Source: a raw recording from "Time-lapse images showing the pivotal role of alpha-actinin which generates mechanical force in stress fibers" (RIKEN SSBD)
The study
The authors use shRNA to knock down all four isoforms of the actin crosslinker alpha-actinin in mouse C2C12 myoblasts and compare these cells with cells expressing a non-targeting shRNA. The dataset contains confocal time-lapse of stress fibers, FRAP of GFP-actin, and migration movies on glass or 2.3 kPa polyacrylamide gel.

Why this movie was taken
It is one of several single-cell migration recordings collected to compare knockdown and control cells on the two substrates. This one shows knockdown cells, seeded sparsely on fibronectin-coated glass and grown overnight. Grey is phase contrast (37 C, 5% CO2), with no fluorescence, so actin and alpha-actinin are not visible. Single panel, 0.441 µm per pixel, field 353 x 265 µm; 25 frames, 10 min apart, 0 to 240 min. No stimulus or drug is recorded. Seven focal planes 2 µm apart were taken; the sharpest plane overall is shown throughout, so material at other heights may blur. Contrast is fixed and bright halos can clip; drift and background are uncorrected. Whole-field brightness changes are probably instrumental, and stationary blurred rings or shading probably optical or out of focus (both inferred).

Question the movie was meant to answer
How do alpha-actinin knockdown myoblasts move and change shape on glass over 4 h, for comparison with control cells and with cells on soft gel?

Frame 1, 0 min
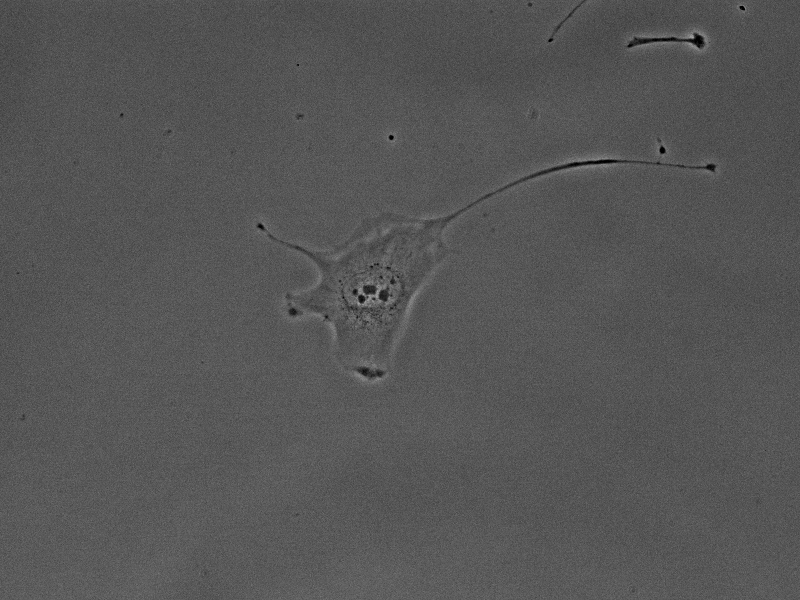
A single C2C12 myoblast, spread on fibronectin, is held out between several anchored corners. Its edges bow inward between them, as expected when a contractile cortex pulls against a few strong adhesions. In a crawling myoblast, actin polymerization pushes out lamellipodia, integrins grip the fibronectin, and myosin II pulls on actin bundles to draw the body forward and peel off the rear. Alpha-actinin crosslinks those bundles and helps tie them to adhesions, so its knockdown asks whether the cell can still coordinate protrusion, traction and release on stiff glass. Actin is unlabelled, so only shape and movement can answer.

The body is thin and flat, showing a large oval nucleus with several dense nucleoli. Granules, probably vesicles, lipid droplets and mitochondria, ring the nucleus and gather more thickly on the side facing the blunt lower end. That end carries a phase-dense, thickened rim, possibly a ruffle or a folded, retracting edge. Opposite it, a thin process more than 100 µm long ends in a small knob, probably a tail left stuck as the body moved away; a shorter one extends on the left. This suggests polarity with poor tail release, but one frame cannot establish direction. The separate slender pieces above may be cell fragments or other cells' processes.

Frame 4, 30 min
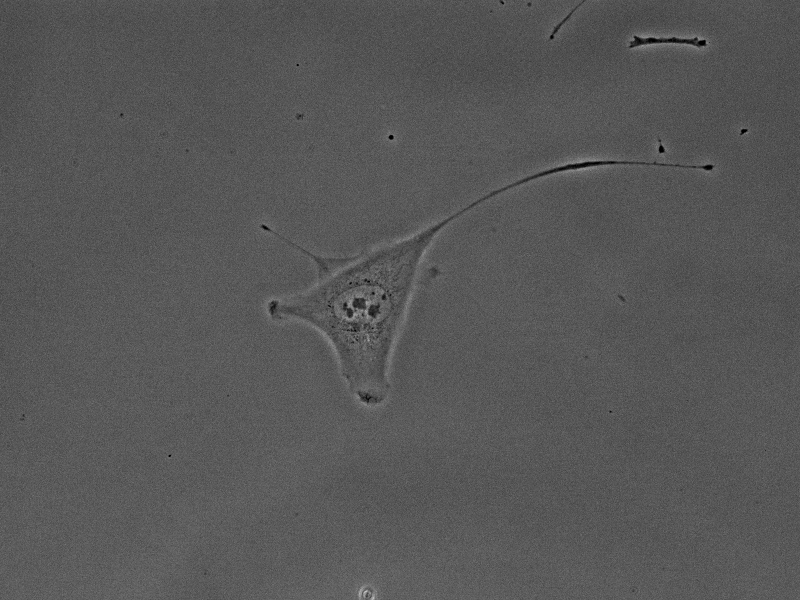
The myoblast is crawling away from its long process, so the polarity suspected earlier is real. The blunt end advances about 11 µm and the nucleus follows by about 8 µm in the same general direction, at a steady 2.7 µm or so every 10 min. The dense rim keeps reshaping as it moves forward, so it is a ruffling leading edge rather than a retracting fold. Actin polymerization there probably lifts membrane that has not yet adhered. The left corner also extends, by about 9 µm, and ends in a dense, ruffle-like cap, so two protrusions now compete to steer the cell.

Behind the nucleus, the ragged lamella withdraws and its margin becomes straight, consistent with myosin contraction under tension. The long tail's tip barely moves, and the upper-left process thins and straightens while its tip stays almost in place. The body is therefore advancing faster than its rear adhesions let go. Without control cells, this cannot be assigned to alpha-actinin loss.

The separate piece keeps remodelling its ends, suggesting a living fragment.

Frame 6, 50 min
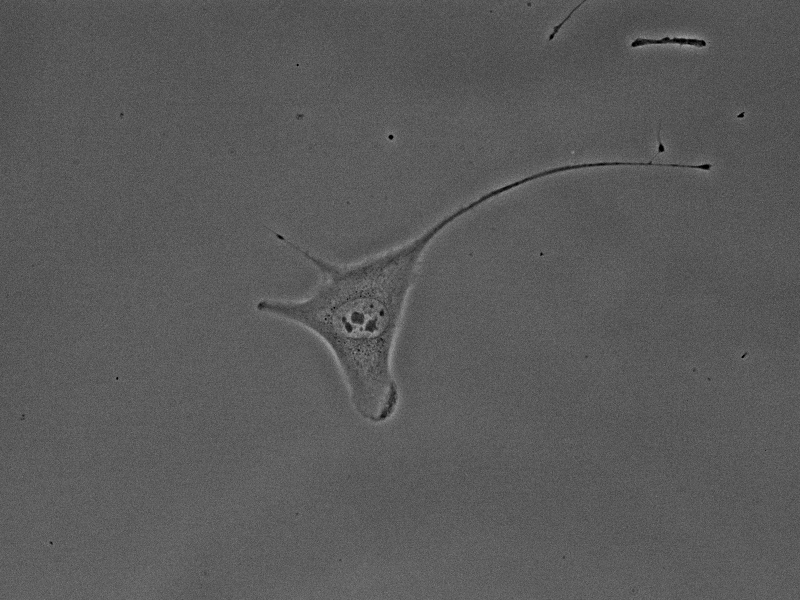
The myoblast's front pushes first, and then the body speeds up and a rear attachment gives way. Its leading edge advances about 6 µm by 40 min and then nearly stops. The nucleus, which keeps its steady pace of about 2.6 µm per 10 min while the front extends, moves nearly 4 µm in the next 10 min, as the upper-left knob speeds its withdrawal toward the cell. The knob leaves a hair-thin thread, probably a retraction fiber still bound to fibronectin, so this rear adhesion can yield, probably to myosin-driven tension.

The dense ruffle shifts from the tip to its tail-facing flank, while the tip becomes flat and smooth, suggesting that this membrane has spread on the glass. The competing left corner extends about 5 µm, then stalls as its ruffle shrinks, so protrusive activity now favours the blunt end.

The long tail's tip remains anchored, but its thickened segment moves some 25–30 µm toward the body. Cytoplasm is probably being drawn back before the tail detaches, so slow release has not stopped retrieval.

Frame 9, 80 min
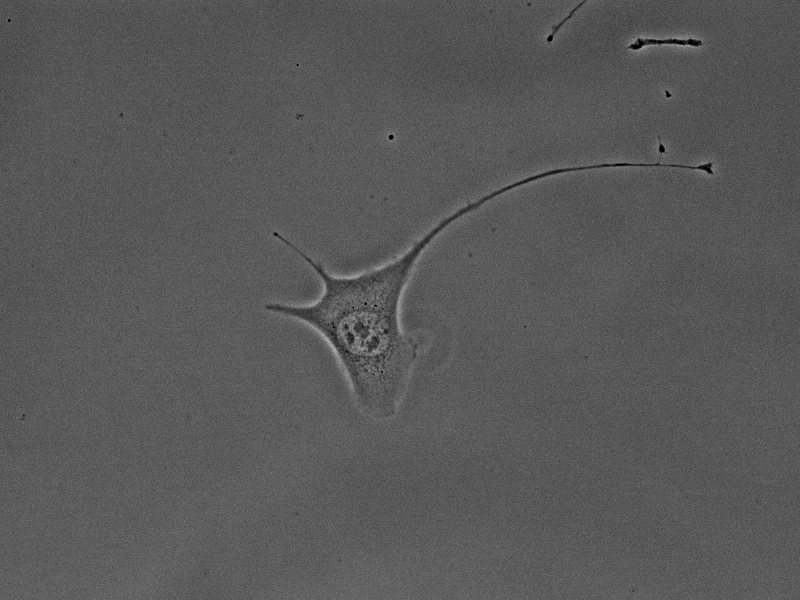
The myoblast moves its protrusive activity from the stalled blunt tip to the tail-facing flank, so the body catches up while the front stays put. The dense ruffle travels about 24 µm up this flank between 50 and 70 min, a little over 1 µm per minute and slowing, to reach the level of the nucleus. Behind it, the inward-bowed edge fills with a thin, pale lamella several micrometres wide. A travelling wave of actin assembly probably lifts membrane first and lets it settle onto fibronectin. The ruffle fades by 80 min, though a blurred, out-of-focus ring partly obscures the site.

The nucleus advances about 6 µm, slowing to 1 µm in the last 10 min, and becomes rounder. Its nucleoli stay visible but lose about a sixth of their contrast by 80 min while nearby granules stay sharp, so the nucleus itself may be starting to change, although a small focus shift is possible. The rear margin tightens into a smoother inward curve, consistent with myosin tension. The left corner loses its cap and withdraws slightly.

The upper-left knob first slides about 13 µm inward, then a dense tip reappears farther out along the thread, so this rear attachment has not let go. The long tail also holds, and its tip splays at 80 min, possibly from local protrusion.

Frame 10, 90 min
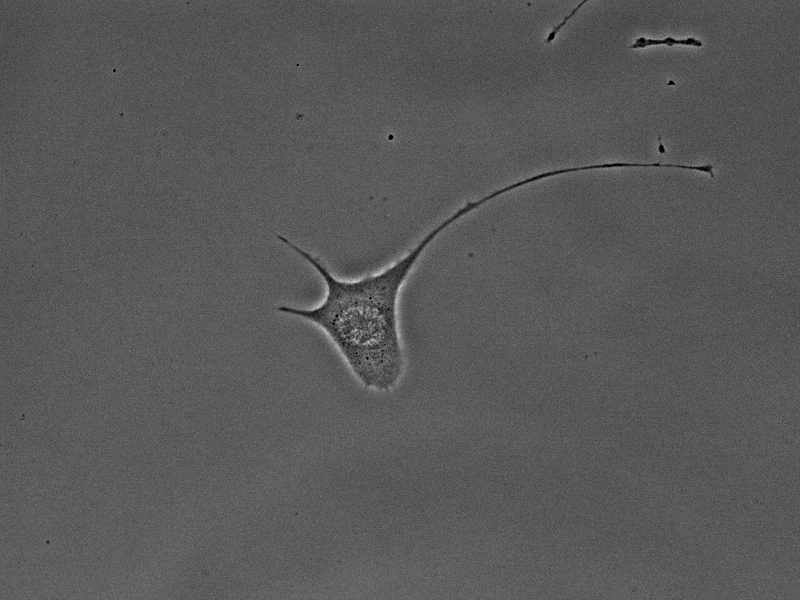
The myoblast abruptly stops crawling and is probably entering mitosis. Its nucleoli, paler but still distinct at 80 min, are gone, and the smooth nuclear outline has given way to a coarse, patchy texture. Chromatin condensation and nucleolar disassembly in prophase, perhaps already with nuclear envelope breakdown, would do this within 10 min. A focal shift could mimic some of it, but the surrounding granules stay sharp.

The cell edge fits that reading. The blunt front pulls back about 13 µm, leaving short jagged points that are probably yielding adhesions, and the left corner shortens by about 6 µm. The flank lamella withdraws completely; it may never have adhered firmly, or its adhesions may have dissolved with those at the front. The nucleus slips back about 4 µm. In other cells, CDK1–cyclin B1 dismantles focal adhesions at mitotic entry by driving breakdown of the integrin activator kindlin (PMC9106588), while RhoA and myosin II stiffen the cortex for rounding.

The long tail's tip still holds, though less splayed, so adhesion loss is uneven. Rounding or division would confirm mitosis; reappearing nucleoli would argue against it.

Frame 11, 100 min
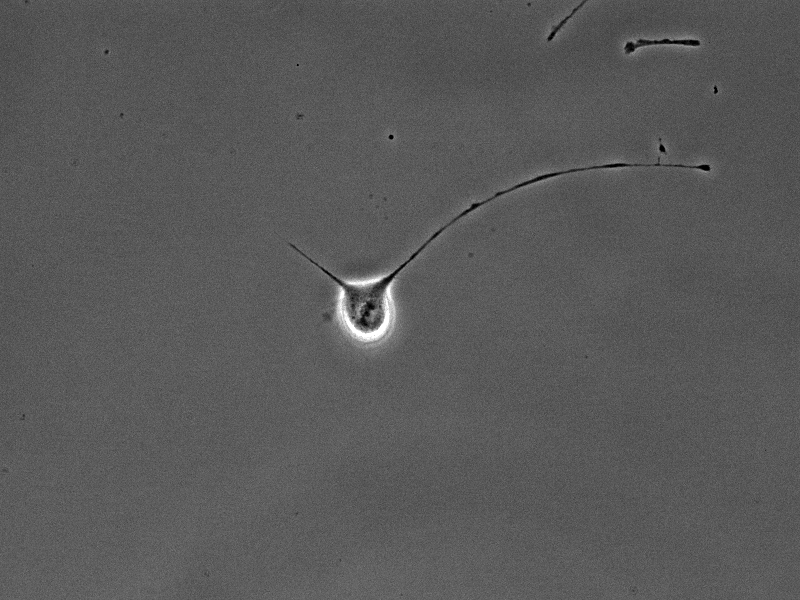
The myoblast rounds up, which strengthens the mitosis reading: within 10 min its flat body becomes a compact, thick cup about 20 µm wide with a strong phase halo. The blunt front retracts about 25 µm and the left corner is absorbed completely, while the rear margin hardly moves. The cell therefore gathers toward its two surviving attachments, as expected if front adhesions dissolve and cortical tension plus osmotic pressure round the body. The loss of alpha-actinin crosslinking has not prevented this contraction.

Inside, the patchy nucleus has given way to a dense, irregular band about 12 µm long, probably condensed chromosomes gathering in prometaphase or near metaphase. Dying cells also round and condense chromatin, but no blebbing is visible.

The long tail thins and beads, probably as cytoplasm drains or tension pearls its membrane, and its splayed tip collapses to a knob that stays put. The upper-left process shortens by about 6 µm. In other cells, such retained fibers help orient the spindle (PMC7614879).

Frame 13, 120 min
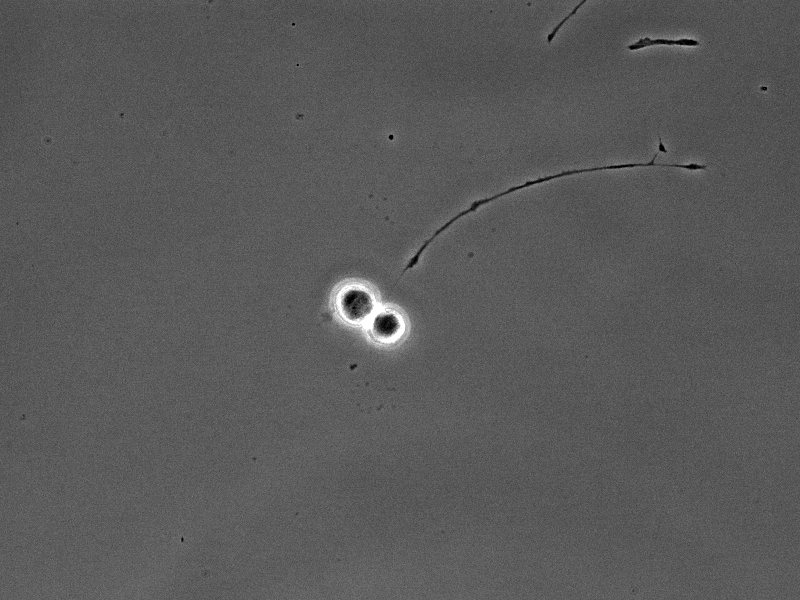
The myoblast enters cytokinesis, confirming mitosis and ruling out the dying-cell alternative. It is still one rounded body with a single dense chromosome mass at 110 min, but by 120 min a deep furrow separates two round halves about 17 µm apart, so most furrow ingression, and probably anaphase, fit within about 10 min. RhoA-driven actin and myosin probably form the contractile ring. In other animal cells alpha-actinin acts as a brake on the ring, and depleting it speeds division (PMC11467475), so rapid ingression in a knockdown cell is not surprising, though one cell cannot show acceleration. Halos hide any midbody, so abscission cannot be judged.

The halves separate nearly perpendicular to the earlier chromosome band, supporting a metaphase plate. Their axis also parallels the upper-left process, which shrinks to a stub by 110 min and then disappears. This fits spindle guidance by retained adhesion, though the long tail lay almost at right angles to it.

The long tail fails to follow: its body-side end is now a swollen knob tapering to a faint thread that fades before the daughters. Cytoplasm is probably stranded there, with the tail severed or barely connected.

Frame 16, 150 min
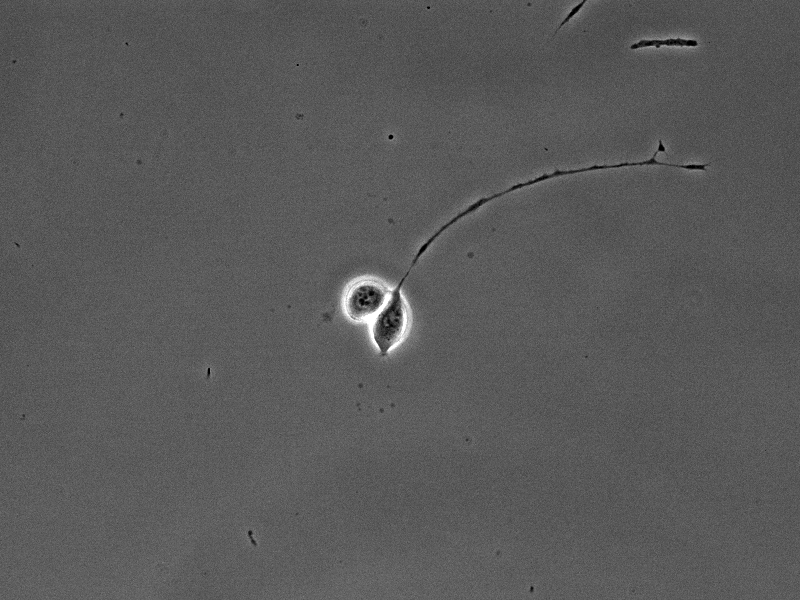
The two daughters leave mitosis at different rates, and one respreads along the mother's old crawling axis. Between 120 and 130 min, the daughter nearer the old front changes from a sphere to a pointed oval. By 150 min it is a spindle about 28 µm long, tapering toward both the tail and the former front. Its sister stays rounded, though a narrower halo, a slightly wider body and a small corner on its outer edge, trailing a fine thread at 130 min, suggest that it is beginning to flatten too. Falling mitotic kinase activity probably relaxes the cortex and lets integrin adhesions rebuild; in other cells retained fibers guide daughters back into the mother's footprint (PMC7614879).

The spindle daughter sends out a short process by 140 min, which joins the old tail by 150 min. The gap of nearly 20 µm, crossed at 130 min only by a faint, broken thread, becomes a continuous dark strand. The tail was therefore probably never severed and has refilled with cytoplasm, although regrowth and fusion cannot be excluded.

Dark spots sharpen in both daughters, especially the round one, probably nucleoli reforming. The daughters stay pressed together, their centres drawing in from about 17 to 14 µm apart instead of separating, so abscission remains unresolved.

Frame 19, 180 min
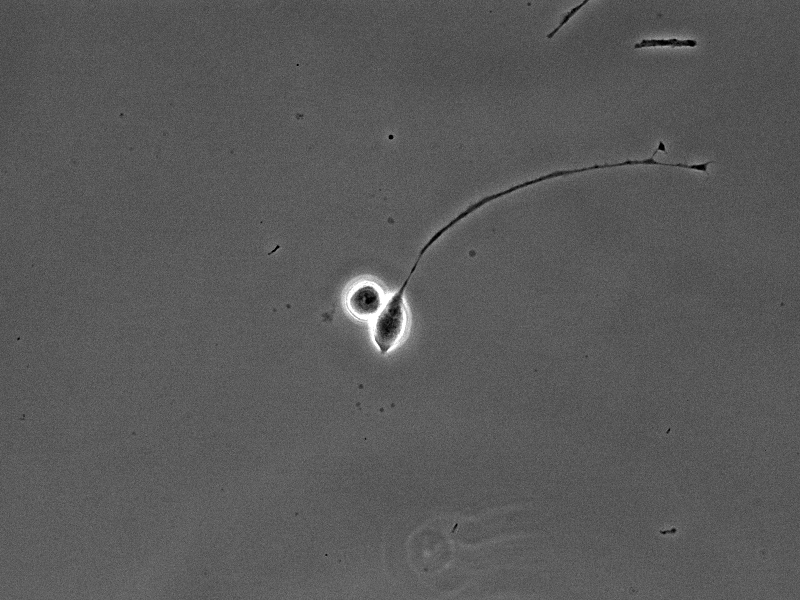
The daughters stay in a post-mitotic pause, neither crawling nor separating 60 min after furrowing was visible. The spindle daughter's pointed front holds one spot without a lamellipodium, so it is anchored but has not resumed protrusion; its neck toward the tail thickens at 170 min and thins again by 180 min. Its sister's outer edge, already slightly cornered, draws out into a sharp, thin, dark margin at 170 min, but by 180 min the cell is round and tightly haloed again. Its first attempt to spread has therefore reversed, probably because adhesion is still too weak to resist cortical tension.

The tail stays continuous, and its beads merge into longer, smoother swellings. Cytoplasm is probably redistributing along it, consistent with a refilled process rather than a severed one. Its far tip broadens into a small fan with fine spikes, suggesting local actin assembly and adhesion while the cell body rests.

Dark spots blur in both daughters and cluster centrally in the round one; nucleolar fusion is possible, but focus may contribute. Whether alpha-actinin loss slows respreading needs controls.

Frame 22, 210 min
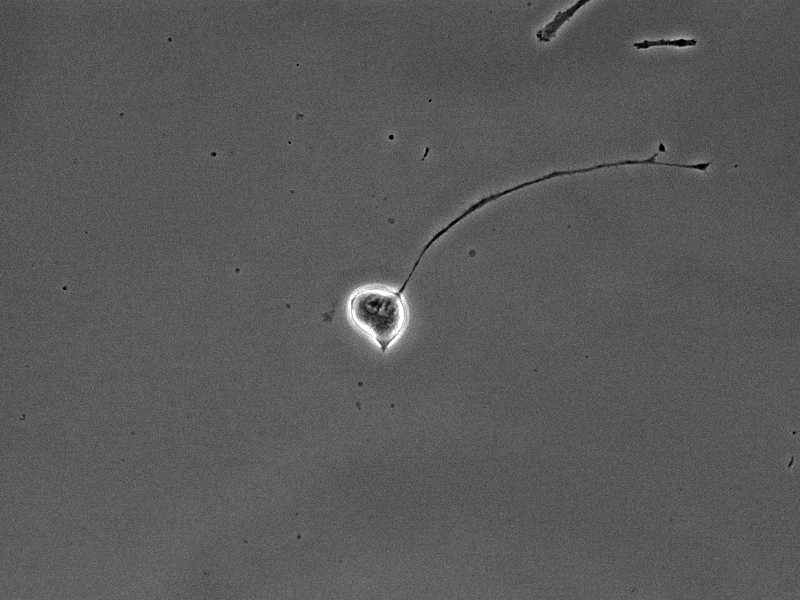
The two daughters appear to rejoin, so cytokinesis has probably failed after deep furrowing. They are still separate at 190 min. By 200 min the cleft between them is filling from the tail side, and by 210 min a single halo surrounds one teardrop-shaped body about 22–25 µm across. If the intercellular bridge was never cut, its contractile ring and midbody could have lost their hold on the membrane, letting cortical tension round both halves back into one, probably binucleate, cell.

Pale folds and dark patches remain near the old boundary, so one daughter overlapping the other is still possible; myoblast fusion is less likely this soon after mitosis. Alpha-actinin loss could weaken furrow stability, but one cell cannot show that. Poor adhesion is another candidate: normal cells need integrin adhesion for abscission (PMC9791049), and neither half has spread well.

The front point and long tail stay attached throughout. Meanwhile, the process entering from beyond the field fans out and thickens at its tip, probably a neighbour's protrusion.

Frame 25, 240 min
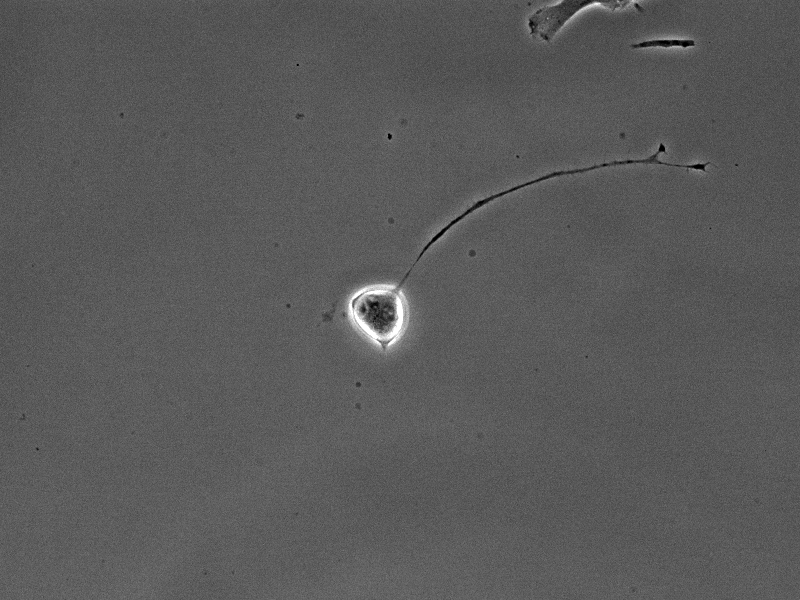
The myoblast stays a single rounded body for the last 30 min, which favours failed cytokinesis over one daughter lying on the other. Its boundary folds fade by 220 min, no cleft reopens, and by 230 min two pale, rounded areas with dark spots lie side by side. These could be two reforming nuclei with nucleoli, though vacuoles or focus could look similar, so a binucleate cell remains probable rather than shown.

The cell does not crawl or respread. Its outer shoulder sharpens into a corner, perhaps a new weak adhesion, while the front point narrows to a small spike that still holds. The tail's base straightens and becomes thin and pale by 240 min, so cytoplasm is probably draining from it under tension, yet both ends stay attached.

The neighbour, by contrast, fans its process into a broad, flat lamella between 220 and 240 min. Knockdown cells can therefore still spread on this glass, so this cell's two-hour stall probably reflects its abnormal mitotic exit. Whether alpha-actinin loss caused that failure needs controls.

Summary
This alpha-actinin knockdown myoblast crawls by coupling front protrusion, probably actin-driven, to contraction, probably by myosin, against adhesions that release unevenly. From 0 to 80 min its front and nucleus each advance 18–19 µm. The rear edge tightens while the long tail's tip stays anchored. By 90 min crawling stops and the nucleoli vanish. By 100 min the cell has rounded up around condensed chromosomes, having lost its front adhesions but not its tail.

A deep furrow separates two round halves by 120 min. The tail-side half elongates and reconnects visibly with the tail by 150 min, while its sister makes a weak attempt to spread and is round again by 180 min. From 200 to 210 min the cleft disappears, and one rounded body persists to 240 min. The likeliest explanation is furrow regression that leaves a binucleate cell, but overlap and refusion after separation are not formally excluded. The final body has a front spike and a thinning tail but does not respread, whereas a neighbour spreads a broad lamella.

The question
The movie answers this partly. Before mitosis (0–80 min), the knockdown cell moves its nucleus about 14 µm per hour, shifts protrusion between the front, the left corner and the flank, and drags a long, slowly releasing tail. Reduced alpha-actinin therefore does not abolish polarity, protrusion, body contraction or partial rear retraction on glass. In two control recordings on glass, five nuclei moved roughly 1–39 µm per 80 min, a range that includes this cell's 19 µm, and control cells also trail long tails; neither feature marks the knockdown here. From 90 min, shape changes reflect mitosis and its abnormal exit, so they should not be scored as ordinary migration. So few cells, with no soft-gel comparison, cannot show whether speed, tail or shape is altered on average, and knockdown efficiency in this cell is unknown. The 0 and 80 min frames show migration; 100, 180 and 240 min show rounding, two halves and one body.

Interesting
1. The furrow apparently regresses 80–90 min after it is first seen. This is not a uniform result of knockdown: in another knockdown recording on glass a cell furrows, both daughters spread within about 30 min and they separate fully about 80 min after furrowing. In other cells alpha-actinin loss speeds division (PMC11467475). Weakened crosslinking, poor adhesion (needed for abscission in normal cells, PMC9791049), a chromosome bridge or phototoxicity could each be the cause. I am fairly confident that two bodies became one, but unsure why. Image membrane, histone and midbody markers in control, knockdown and rescued cells, and count binucleate cells.

2. The tail survives mitosis, beads, then refills; a side thread thickens from about 110 min, and the far end, already splayed at 80–90 min, forms a spiny fan again by 170 min. Two other dividing knockdown cells also keep beaded processes, so this is probably ordinary mitotic anchorage. Remote adhesions may escape mitotic disassembly and keep local actin assembly going. I am confident that the tail persists, less so about the mechanism. Image paxillin and actin, and cut the tail by laser before mitosis.

3. A separate piece with no visible nucleus reshapes its ends strongly until about 120 min, then quiets and shortens from about 34 to 28 µm with little net travel. It may be a living fragment torn from an unreleased tail that is slowly losing activity; I am moderately sure. Stain DNA and membrane potential, and compare fragment frequency with control cells.

